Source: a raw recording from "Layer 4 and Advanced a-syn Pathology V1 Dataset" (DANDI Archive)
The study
Alpha-synuclein preformed fibrils, which seed Lewy-like aggregates, were injected into mouse primary visual cortex (V1), and neuronal calcium was imaged there in vivo: in layer 4 at 3-6 months, and in another mouse line at an advanced stage of pathology.

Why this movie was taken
It is one of many recordings made to follow V1 activity after injection. Live Scnn1a-Cre:GCaMP8s mouse 1420, 3 months after injection; the file does not say whether it got fibrils or was a control. GCaMP8s, targeted mainly to layer 4 excitatory neurons, brightens when they fire; it does not label aggregates. The run is labelled DG, read as drifting gratings; stimulus times are not stored. Two-photon imaging at 10 frames/s, 4 raw frames averaged per movie frame (0.4 s); 150 frames, 0-59.6 s, excerpted from the middle of a longer run (raw frames 635-1234 of 1500). Left: fluorescence, fixed contrast. Right: same field, dF/F against each pixel's 30th percentile in the clip, black 0% to white +64%; fine speckle is noise, embossed edges are tissue motion. Frames were rigidly aligned and smoothed; bleaching was not corrected. Scale not recorded; the picture may be rotated or mirrored.

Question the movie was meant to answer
Which labelled cells, if any, change in calcium during the visual stimulation run, when, and how are any changes distributed over the field?

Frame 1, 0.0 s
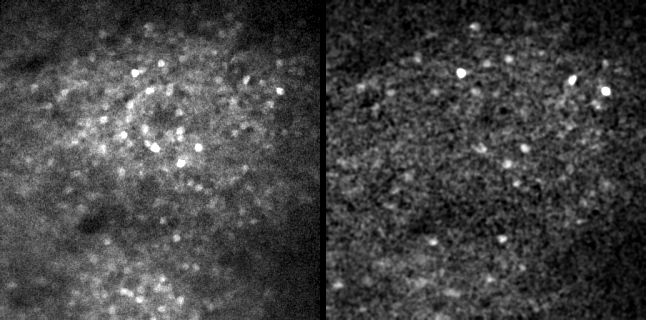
Layer 4 excitatory neurons of mouse V1 are being watched here in the living brain. They receive visual input from the thalamus and pass it on mainly to layer 2/3; when one fires, calcium enters through voltage-gated channels, binds GCaMP8s and brightens the soma. In other work, many mouse V1 neurons respond selectively to grating orientation or direction, with differently tuned cells largely intermingled and only weakly clustered [PMC4974656], so a grating would be expected to recruit a scattered subset. The wider study asks whether seeded alpha-synuclein pathology alters such activity, but this animal's treatment is unknown and aggregates are not visible.

The network is now active at two levels. Three somata, two of them near each other and the third well apart, exceed the top of the dF/F scale, and perhaps a dozen others are moderately raised. The diffuse neuropil signal between them is also up, by about 16% in both clusters and the dim band, so a weak rise in an ordinary soma may belong to this shared signal and not to its own firing. Several cells with bright raw fluorescence show only modest dF/F, so their brightness probably reflects high indicator content or resting calcium. Labelled somata are densest in a main cluster and a smaller one beyond a dim band; the dark patches are probably blood vessels or their shadows. Because the clip starts mid-run, these cells may be responding to a grating or firing spontaneously.

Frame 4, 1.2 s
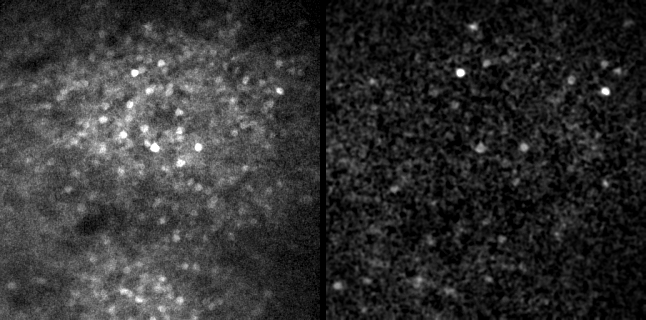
The network is quieting: most of the cells active at the start are losing calcium, while a few hold theirs. Of the two strongly active neighbours, one falls from about 80% dF/F to about 30%, with roughly half of that drop by 0.4 s. Several moderately raised cells also fade into the background. This pace suits neurons that have stopped or slowed firing, with pumps and exchangers clearing calcium as GCaMP8s releases it.

The other neighbour and the distant third cell stay above the dF/F scale. In raw fluorescence the neighbour declines unevenly, from about 100% to 75%, dipping and partly recovering, so it is probably still firing at a lower rate; the distant cell is clipped in both panels and a slow decline there cannot be excluded. A further cell beside the active pair brightens by 0.4 s, peaks at 0.8 s and is fading at 1.2 s, a brief burst of its own. Nearby cells therefore follow different time courses.

Diffuse dF/F between somata falls unevenly from about 16% to 6%, by similar amounts in both clusters, perhaps because shared input to the neuropil is waning, as after a grating ends, although a small focal shift could contribute.

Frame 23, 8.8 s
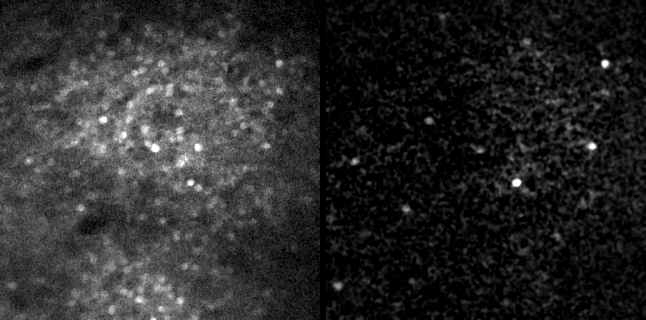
The layer 4 network falls nearly silent and then recruits a second, mostly different set of neurons. By 2.4 s the two cells that had stayed above the dF/F scale are at about half of it or less, so their strong firing had eased, and by 3.2 s the neuropil has fallen below baseline and few somata stand out. The distant cell declines slowest and is still moderately raised at 4.0 s.

Activity returns in sequence. An outlying cell and one in the dim band below the ring rise at 4.0-4.4 s, then a cell at the edge of the main cluster is bright from 5.6 to 6.4 s and fading by 7.6 s. By then three widely separated cells exceed or reach the top of the scale, the dim-band cell among them, and two more flash at 8.0 s, one near the vessel-like patch and one at the ring. Neuropil brightens too, peaking near 6.8 s and most visibly around the responding side, suggesting shared input rather than isolated spiking. By 8.8 s this diffuse signal and most weaker cells have declined, while the three strongest persist.

Of the three leaders at the start, only the neighbour that had held its calcium longer rejoins, moderately; the distant cell fades to baseline. Differently tuned cells responding to a new grating direction could explain this turnover, but without stimulus times, spontaneous or arousal-linked activity remains possible.

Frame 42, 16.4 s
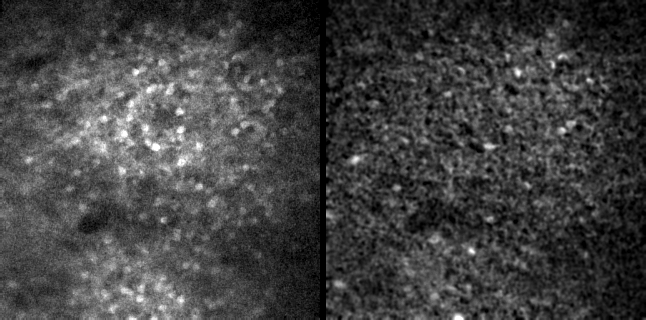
The second responding group shuts off, and the layer 4 network goes through a near-silent spell before activity returns in a different form. Two of its three strongest cells have lost most of their calcium by 10.0 s; the third stays bright then and is weak by 11.2 s, so it probably fired longer.

At 12.0 s the diffuse signal jumps across the whole field within 0.4 s, by about 13% dF/F, with few strong somata; it peaks near 12.8 s and is gone by 14.0 s. By 15.2 s several scattered cells in both clusters are moderately raised. They build as neuropil climbs again to about 15% at 16.4 s, in both clusters and the dim band alike. So even a rise could come from widespread subthreshold or axonal input or an arousal change; in other V1 recordings neuropil fluctuates coherently over at least 200 micrometres [PMC5519560]. The vessel-like patch rises less, which would suit a tissue signal, but it lies too near the dark level to be decisive. Edge-like bright and dark pairs show that tissue also moved, so movement or a focal shift may contribute.

One cell in the smaller cluster climbs from 14.8 s and now exceeds the scale, though it lies at the field edge. Without stimulus times, a grating response cannot be assigned.

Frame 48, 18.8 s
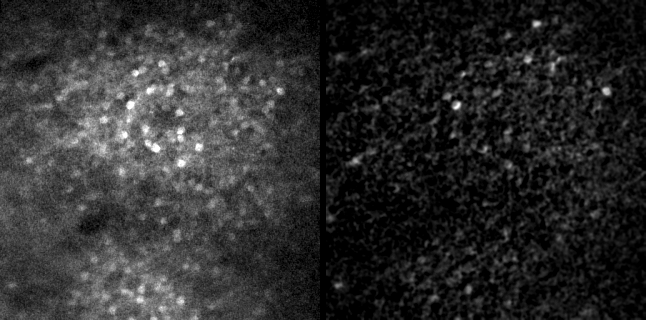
The layer 4 network comes out of its widespread, diffuse activation and returns to sparse firing by a few separate neurons. The neuropil signal stays raised through 17.6 s, drops quickly by 18.0 s, and by 18.4-18.8 s is about half its earlier height or less, remaining most raised in the main cluster. Around 17.2 s the ring of bright somata in the main cluster blurs and partly dims, with sharp negative dF/F patches, and it is crisp again by 18.0 s. The tissue therefore probably shifted in depth, so part of the diffuse rise noted earlier may be movement; arousal accompanying that movement could also have contributed.

As the background falls, individual cells emerge. One at the upper margin of the main cluster and one at its far side, the longer-lasting neighbour of the opening pair, are up at 18.4 s and brighter at 18.8 s. A ring cell climbs over about 0.8 s to become the brightest of them, as expected of several spikes whose calcium adds up. Their wide separation and differing time courses argue against simple refocusing. These could be neurons sharing a tuning preference, or spontaneous firing. The smaller cluster's edge cell has faded.

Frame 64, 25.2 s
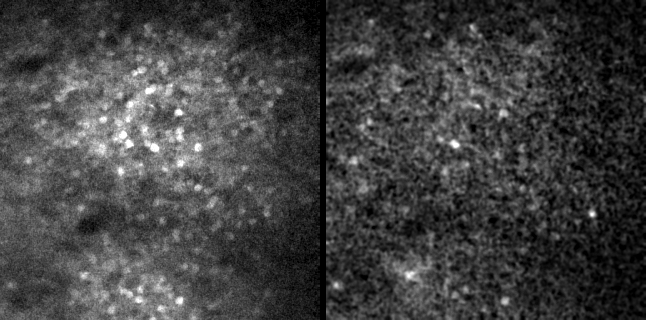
The layer 4 network goes through a second field-wide rise, falls silent, and then recruits new neurons one after another. From 19.6 s neuropil rises in both clusters, with one soma between the smaller cluster and the dim band strongly active at 20.0 s and the distant cell of the opening frame briefly up at 19.6 s. This signal eases slowly through 21.2 s and drops to baseline at 21.6 s, and by 22.0 s almost no cell stands out. The ring cell of 18.8 s holds through 19.6 s and is lost by 20.8 s, so it was active for a second or more.

At 22.8-23.2 s two neurons in the dim band between clusters exceed or approach the top of the scale, one beside the vessel-like patch. A cell far from both peaks at 23.6 s, and one in the smaller cluster at 24.0-24.4 s, while the first two weaken. By 25.2 s the far cell is nearly lost and the smaller-cluster cell is fading, and a close neighbour of the far one is bright. Such staggered peaks could reflect different tuning or response phase, or spontaneous bursts.

Neuropil is up in both clusters throughout this sequence, reaching about 15% at 25.2 s. The ring's appearance has changed by then, so its new bright soma may partly reflect tissue movement.

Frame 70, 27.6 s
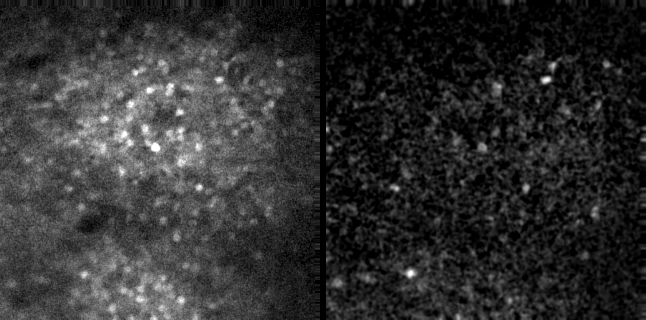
The layer 4 network now recruits a scattered group of neurons almost together, then lets go of most of them within about a second. After a blurred moment at 26.0 s, a cell at the margin of the main cluster and one inside the ring exceed the scale at 26.4 s. A neighbouring ring cell, and the dim-band cell below the ring that had been bright at 22.8-23.2 s, strengthen to join them by 26.8 s, with several weaker somata. The inner cell is much weaker by 27.2 s, the marginal cell stays bright longer, and most are low by 27.6 s, consistent with a short shared burst and calcium clearance.

This near-synchrony differs from the earlier staggered peaks and could reflect common visual input or arousal, since the tissue also moves around this time. Refocusing alone does not readily explain why selected somata peak and fade differently. However, the ring soma bright at 25.2-25.6 s fades with the blur, supporting the earlier caution about it.

Neuropil falls from about 15% to 6%, though a focal shift may contribute. One smaller-cluster cell stays active and brightens again at 27.6 s.

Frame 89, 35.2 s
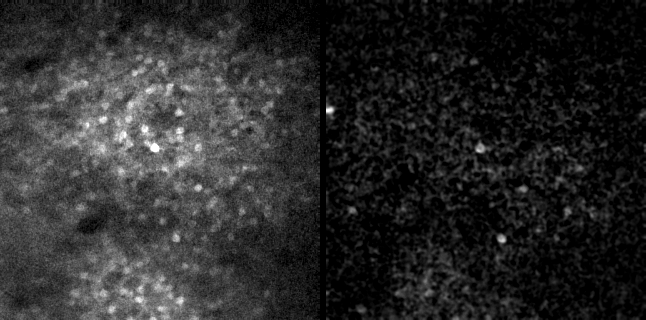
The layer 4 network enters its longest quiet spell so far, then begins to fire again in a few separate cells. The smaller-cluster cell bright at 27.6 s is lost by 28.8 s, while a cell at the far margin of the main cluster fades more slowly and is almost gone by 30.0 s. Neuropil sinks to about 10% below baseline around 30 s in both clusters and stays at or under baseline until 34.4 s. Firing is rare meanwhile: one cell at the cluster's flank for a single frame at 30.0 s, a weak ring cell at 31.2 s and another flank cell at 32.0 s. The ring remains sharp throughout, so the silence probably reflects little firing rather than lost focus. A blank interval, a grating few of these cells prefer, or a quieter behavioural state could each explain it.

A cell at the field edge rises unevenly from 32.8 s, is moderately active at 34.0 s and is strongly so at 35.2 s. The ring's brightest soma and a dim-band cell then rise too, with modest neuropil increases in both clusters. This suggests shared input is returning, though its source is unknown.

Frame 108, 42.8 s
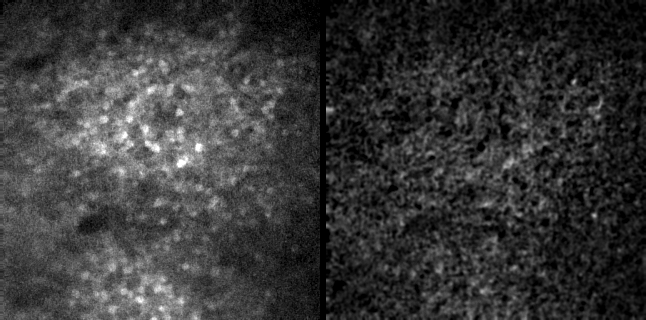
The layer 4 network hands its activity briefly to other neurons, falls into another deep quiet spell, then shows a field-wide rise with little clear somatic firing. By 36.4 s the ring soma and dim-band cell active at 35.2 s have faded, while a neighbour of the latter is bright from 36.0 s and a few cells on the main cluster's flank rise moderately. Nearly all are lost by 37.6 s, and at 39.2 s the neuropil lies about 10% below baseline while the ring stays sharp, so shared input has probably dropped. The field-edge cell outlasts them, holding to 37.6 s and weakening by 39.2-40.0 s, which suggests prolonged firing, although its position makes edge motion hard to exclude.

A weak diffuse rise at 40.4 s is gone by 41.6 s. With it the edge cell brightens again and a flank cell beyond the ring flashes at 40.8 s, so somatic firing and the diffuse signal return together here. A stronger rise begins at 42.4 s and spans both clusters at 42.8 s, but streaked dF/F and a changed set of bright ring somata show that tissue moved. Arousal-linked input may contribute, but those newly bright somata cannot be read confidently as firing.

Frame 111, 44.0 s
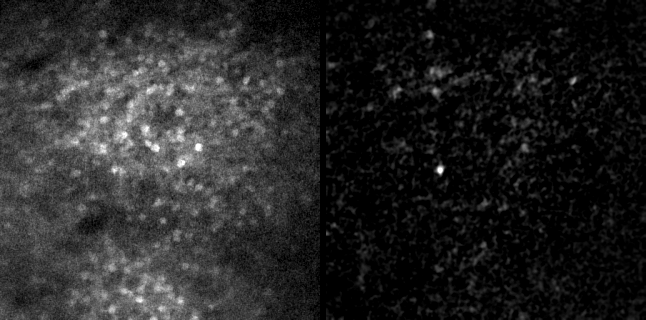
The layer 4 network turns from diffuse, field-wide activation to firing by a few distinct neurons, led by one cell at the margin of the main cluster near the vessel-like patch. That soma is indistinct at 42.8 s, exceeds the dF/F scale by 43.2 s and is still very bright at 44.0 s, though its bright core has narrowed. This fits a strong spike burst followed by the start of calcium clearance, with clipping hiding the true peak.

At 43.6 s a small group on the opposite side of the main cluster, a flank cell and one smaller-cluster cell are moderately raised. The smaller-cluster cell is nearly lost by 44.0 s, the group weakens, and another cell appears at the cluster's outer margin. Neuropil falls to near baseline by then, so shared input has probably waned, although the tissue's return toward its usual position may contribute. The leading cell's persistence as the background falls favours real firing, whether grating-driven or spontaneous.

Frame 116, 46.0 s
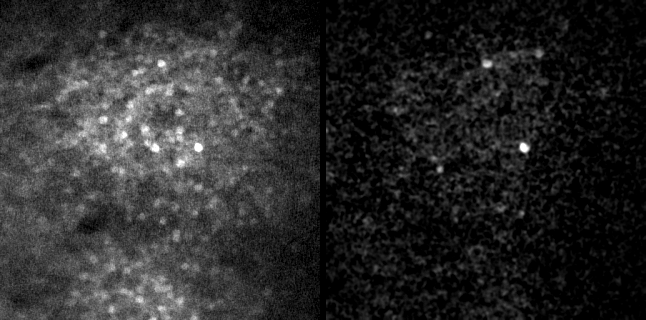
The layer 4 network passes from a lull to a new sparse group of neurons while the earlier leading cell winds down. By 44.4 s the other cells have nearly gone and neuropil is at baseline. The leading cell near the vessel-like patch then dims only gradually, remaining visible at 46.0 s; this slow, uneven decline suggests some continued spiking beyond simple calcium clearance.

A dim-band cell is briefly up at 45.2 s and weakening by 45.6 s. By then, a soma at the upper margin of the main cluster and one on the ring's outer side have risen. The marginal cell holds its level, whereas the ring-side cell exceeds the scale at 46.0 s, as expected if its firing is building. That soma was already bright in raw fluorescence, so high indicator content or resting calcium does not preclude a strong response.

Neuropil rises modestly in the main cluster from 44.8 s, suggesting returning shared input. The ring stays sharp, so refocusing is an unlikely explanation, but a grating response remains unproven.

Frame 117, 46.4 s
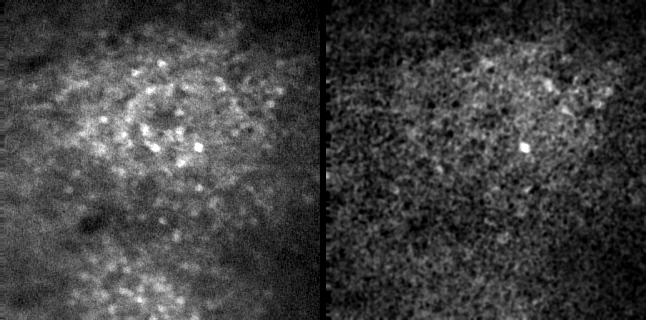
The layer 4 network shifts within 0.4 s from sparse firing to another field-wide rise, the sharpest single-frame jump so far together with the one at 12.0 s. Neuropil dF/F climbs by about 12-13% in both clusters and the dim band, most on the main cluster's flank beyond the ring-side cell, and less over the vessel-like patch. Many raw somata blur or dim at the same time, and small dark spots appear in dF/F, so a shift in depth may explain part of the change. The tissue is not displaced sideways more than usual, unlike at 16.4 and 42.4-42.8 s, so a real calcium rise from shared visual or arousal-linked input is at least as likely; this frame cannot separate the two.

The ring-side cell stays above the scale through the disturbance, so its calcium remains high from continued firing or incomplete clearance. The upper marginal cell loses much of its distinct signal, and the earlier leading cell is barely distinguishable from the raised background. Several flank somata appear moderately raised, but their smeared outlines leave firing there uncertain.

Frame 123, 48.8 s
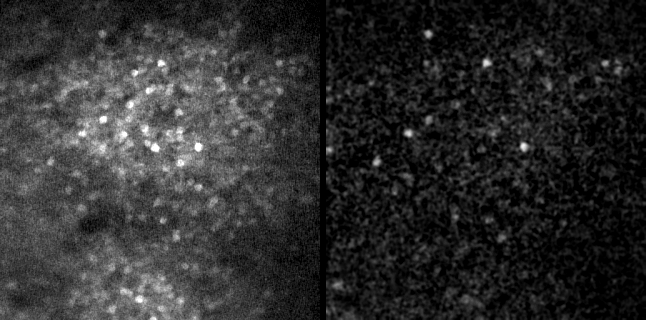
The layer 4 network keeps its diffuse signal raised and turns it into a broader, staggered recruitment of individual neurons, most of which then wind down. As neuropil slowly eases after 46.4 s, a flank cell beyond the ring peaks at 46.8 s and fades over the next second, while a dim-band cell and one on the opposite flank stay strong through 47.2 s. The dim-band cell then fades, but the opposite-flank cell persists. By 48.0 s roughly a dozen scattered somata are raised, including a ring cell, a pair at the far margin and cells along the outer cluster. Sharp somata with differing onsets favour real firing, possibly from shared visual or arousal-linked input, although streaks at 48.0 s show some residual motion.

By 48.8 s neuropil has dropped to about 5% and most of these cells are weaker. The marginal cell first bright at 45.6-46.0 s had returned at 48.0-48.4 s and is still raised. The ring-side cell, roughly halved at 47.6 s but never lost, begins to rise again at 48.8 s, as expected if it resumed spiking. Whether a grating drives it remains unknown.

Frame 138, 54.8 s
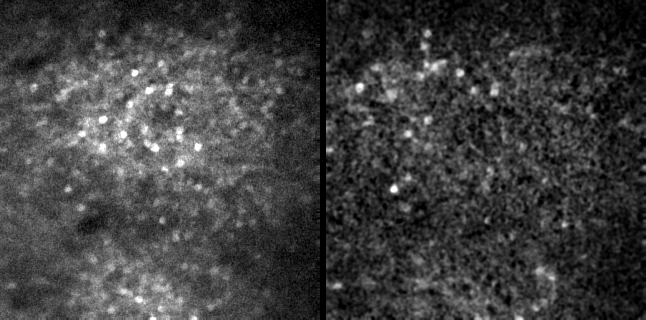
The layer 4 network drops into a brief field-wide trough, then two neurons fire for seconds before wider recruitment begins. At 49.6 s the neuropil is about 5% below baseline while the ring stays sharp, so shared input has probably fallen, although a uniform dip in detected light could contribute. The ring-side cell brightens to 49.2 s and has faded by 50.8 s, suggesting that its second burst was short.

By then an outlying cell beyond the main cluster exceeds the scale and a flank cell nearer the vessel-like patch is strongly raised. They behave differently. In raw fluorescence the outlying cell climbs to about 150% dF/F at 51.6 s, the strongest response so far, then halves by 52.8 s, so clipping hides a peak and a tapering of its firing. The flank cell holds near 60-70% from 50.8 through 52.4 s, so it is probably spiking repeatedly. A ring soma jumps above the scale by 53.6 s as neuropil rises modestly. At 54.8 s that soma and the outlying cell are weaker, the flank cell has brightened again, and a group along the cluster's opposite edge is up.

The scattered, sharp somata favour real firing, perhaps with a grating, but elongated patches there and an arc in the smaller cluster suggest tissue movement.

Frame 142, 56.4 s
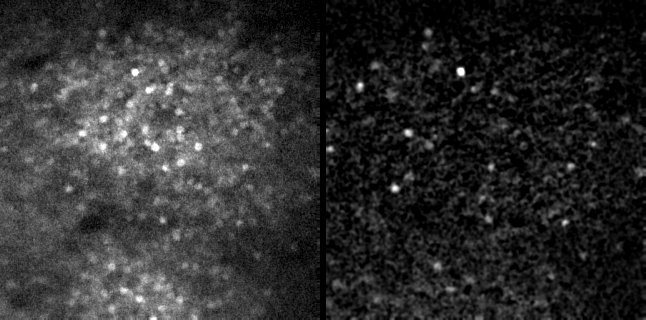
The layer 4 network narrows from a broad, diffuse activation to a few strongly active, widely separated neurons. The cell at the upper margin of the main cluster, which is the distant cell that led at 0 s, is well raised at 54.8 s, reaches the top of the scale by 55.2 s and stays there through 56.4 s, so it is probably firing repeatedly. A flank cell follows, strongest at 55.6-56.0 s and then easing, and another farther out behaves similarly. The flank cell near the vessel-like patch holds near 60% from 55.2 s without decaying, which suggests continued spiking.

The group along the cluster's edge is streaked at 55.2 s and mostly faint by 56.4 s, so movement probably contributed to its rise. The sharp, lasting somata are harder to explain that way; they could share tuning to a grating or arousal-linked drive.

Between 56.0 and 56.4 s the background falls abruptly almost everywhere while the strongest cells persist. Shared neuropil input may have dropped, but such a uniform fall could also reflect less detected light, as at 49.6 s, and would exaggerate the weaker cells' fading.

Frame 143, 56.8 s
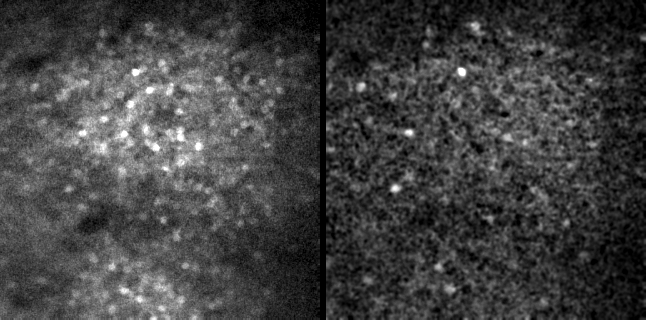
The layer 4 network keeps its few strongly active neurons going while diffuse signal returns around them. The cell at the upper margin of the main cluster stays above the dF/F scale, now for more than a second, and two cells on the flank toward the vessel-like patch remain bright. GCaMP8s would normally dim noticeably over this time without new spikes, so these cells are probably still firing. A fourth cell, farther out on that flank, weakens, and several moderately raised somata fade into the background.

Neuropil dF/F rises within 0.4 s, most in the main cluster, reversing much of the fall at 56.4 s. So quick a dip and rebound need not mean that shared input stopped and restarted. Several ring somata soften or dim in raw fluorescence and small dark dF/F spots appear, so tissue displacement probably contributes, with arousal-linked input possible. A new patch beyond the upper margin and faint spots near the ring are therefore uncertain as firing.

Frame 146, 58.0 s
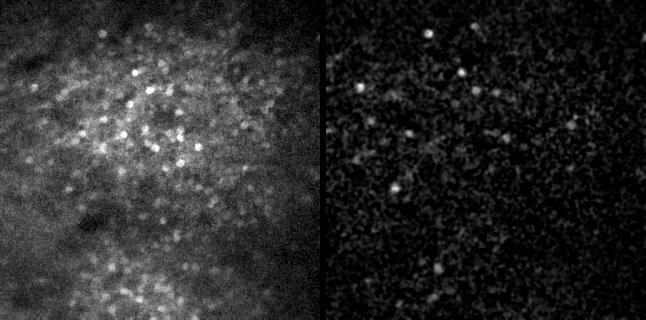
The layer 4 network brings in more scattered neurons, some of them active before, while its diffuse signal ebbs and the earlier leaders begin to wind down. The patch beyond the upper margin, uncertain at 56.8 s, sharpens into a bright soma at 57.2 s and weakens by 58.0 s, which supports a brief burst there. The outer-flank cell that was fading brightens again at 57.2 s and remains well raised, suggesting renewed spiking. The outlying cell that fired most strongly at 50.8-52.4 s, and had since sunk to a moderate level, strengthens again at 58.0 s, also in raw fluorescence, so it is probably firing anew.

A pair near the ring and a cell on the cluster's opposite side also appear at 57.6 s, but they may partly reflect refocusing as the tissue settles. They ease by 58.0 s, as do the upper marginal cell and a flank cell.

Neuropil falls nearly everywhere by 58.0 s; shared input may be waning, although less detected light could contribute. The outlying cell's rise against this fall favours genuine, cell-specific activity, but not necessarily a grating response.

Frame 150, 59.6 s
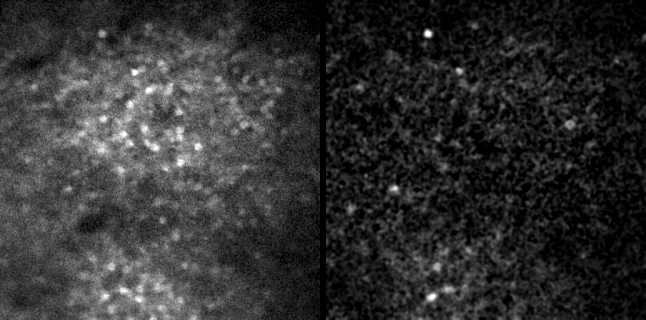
The layer 4 network sheds much of its scattered main-cluster activity, while activity becomes more prominent in the smaller cluster. The outlying cell near the upper margin climbs to about 80% dF/F at 58.8 s and settles near 60%, close to the top of the scale, to the end, so it is probably still firing. The flank cell near the vessel-like patch brightens again at 58.8 s and eases by 59.6 s, suggesting renewed spikes, whereas the outer-flank cell is almost lost by then.

In the smaller cluster, one soma peaks at 58.4 s and eases only partly by 59.6 s, so some firing probably continues. A second rises gradually from 58.0 s, then doubles at 59.2 s, but an arc joins it to a neighbour, resembling the earlier motion artefact, so its firing is less certain.

Neuropil rises broadly at 58.8 s and remains raised mainly around the smaller cluster at 59.6 s. Persistent dark dF/F spots and softened ring somata suggest that tissue displacement contributes. The clip ends with sparse, shifting activity whose link to gratings remains unproven.

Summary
Layer 4 excitatory neurons relay thalamic visual input within V1; spikes admit calcium, which brightens GCaMP8s. Over the minute, these cells were active in small, scattered, changing groups separated by quiet spells, on top of a diffuse signal that swung from about 11% below to 16% above baseline almost in unison across the field. Three strong cells led at 0 s with the diffuse signal high; two had lost most of their signal by 2.4 s and the distant one about half. A mostly different group rose around 7.6-8.8 s. Staggered responses followed at 22.8-25.2 s, a nearly synchronous group at 26.4-26.8 s, then the longest quiet spell, to about 34 s. One cell led at 43.2-44.0 s and declined slowly. Broader recruitment came at about 48 s; two cells led from 50.8 s, one peaking near 150% dF/F at 51.6 s, and wider activity followed from 53.6 s to the end. Somata were busiest when the diffuse signal was high: about seven were strongly raised per frame in its top quarter, under one in its bottom quarter. Abrupt rises at 12.0 and 46.4 s nevertheless began with few clear somata.

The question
The movie answers this partly. Many labelled cells change in calcium, but only a minority at any moment, at most about 15 strongly. Responders are scattered through the main cluster, its margins, the dim band and the smaller cluster, without an obvious spatial order, whereas the diffuse signal is nearly uniform. The 0.0 s frame shows three strong cells; 18.8 s a sparse, mostly different set; 44.0 s a single dominant cell; 54.8 s wider activity, partly motion-affected; and 59.6 s an outlying cell near the upper margin plus smaller-cluster cells, one less certain. Without stimulus times, neither grating responses nor tuning can be assigned, and with treatment unknown the movie says nothing about alpha-synuclein's effect.

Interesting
1. Some somata return to activity. The distant cell of 0.0 s is again above the scale at 55.2-57.2 s; its neighbour-pair member that lasted longer returns at 6.4-8.4 and 18.4-19.2 s; a dim-band cell is strong at 22.8-23.2 and 26.8 s; and the outlying cell near the upper margin peaks at 51.6 and 58.8 s. They may differ in tuning or excitability. Recurrence is fairly certain, its cause is not; aligning repeated trials to stimulus times would test this.

2. The diffuse swings track somatic recruitment better than tissue displacement. Sideways motion is clear at 16.4 and 42.4-42.8 s but not generally larger when the signal is high, so shared visual or arousal-linked input is plausible; coherent neuropil fluctuation is known in V1 [PMC5519560]. Depth shifts and changes in detected light are not excluded. Another grating run of this mouse, and one of another mouse, show equally uniform swings; two spontaneous runs, one at a later month, show smaller ones, suggestive but not matched. Stimulus times, running and pupil records, and a calcium-insensitive reference fluorophore would separate these causes.

3. Activity durations differ: the ring cell of 18.8 s is lost by 20.8 s and the outlying cell halves within about 1.2 s of its 51.6 s peak, whereas the flank cell near the vessel-like patch stays raised from 50.8 s to the end. This could reflect input or intrinsic excitability, including disease-related change, which is only a guess. Spike inference, targeted recordings and comparison of known fibril and control animals with aggregate staining could test it.

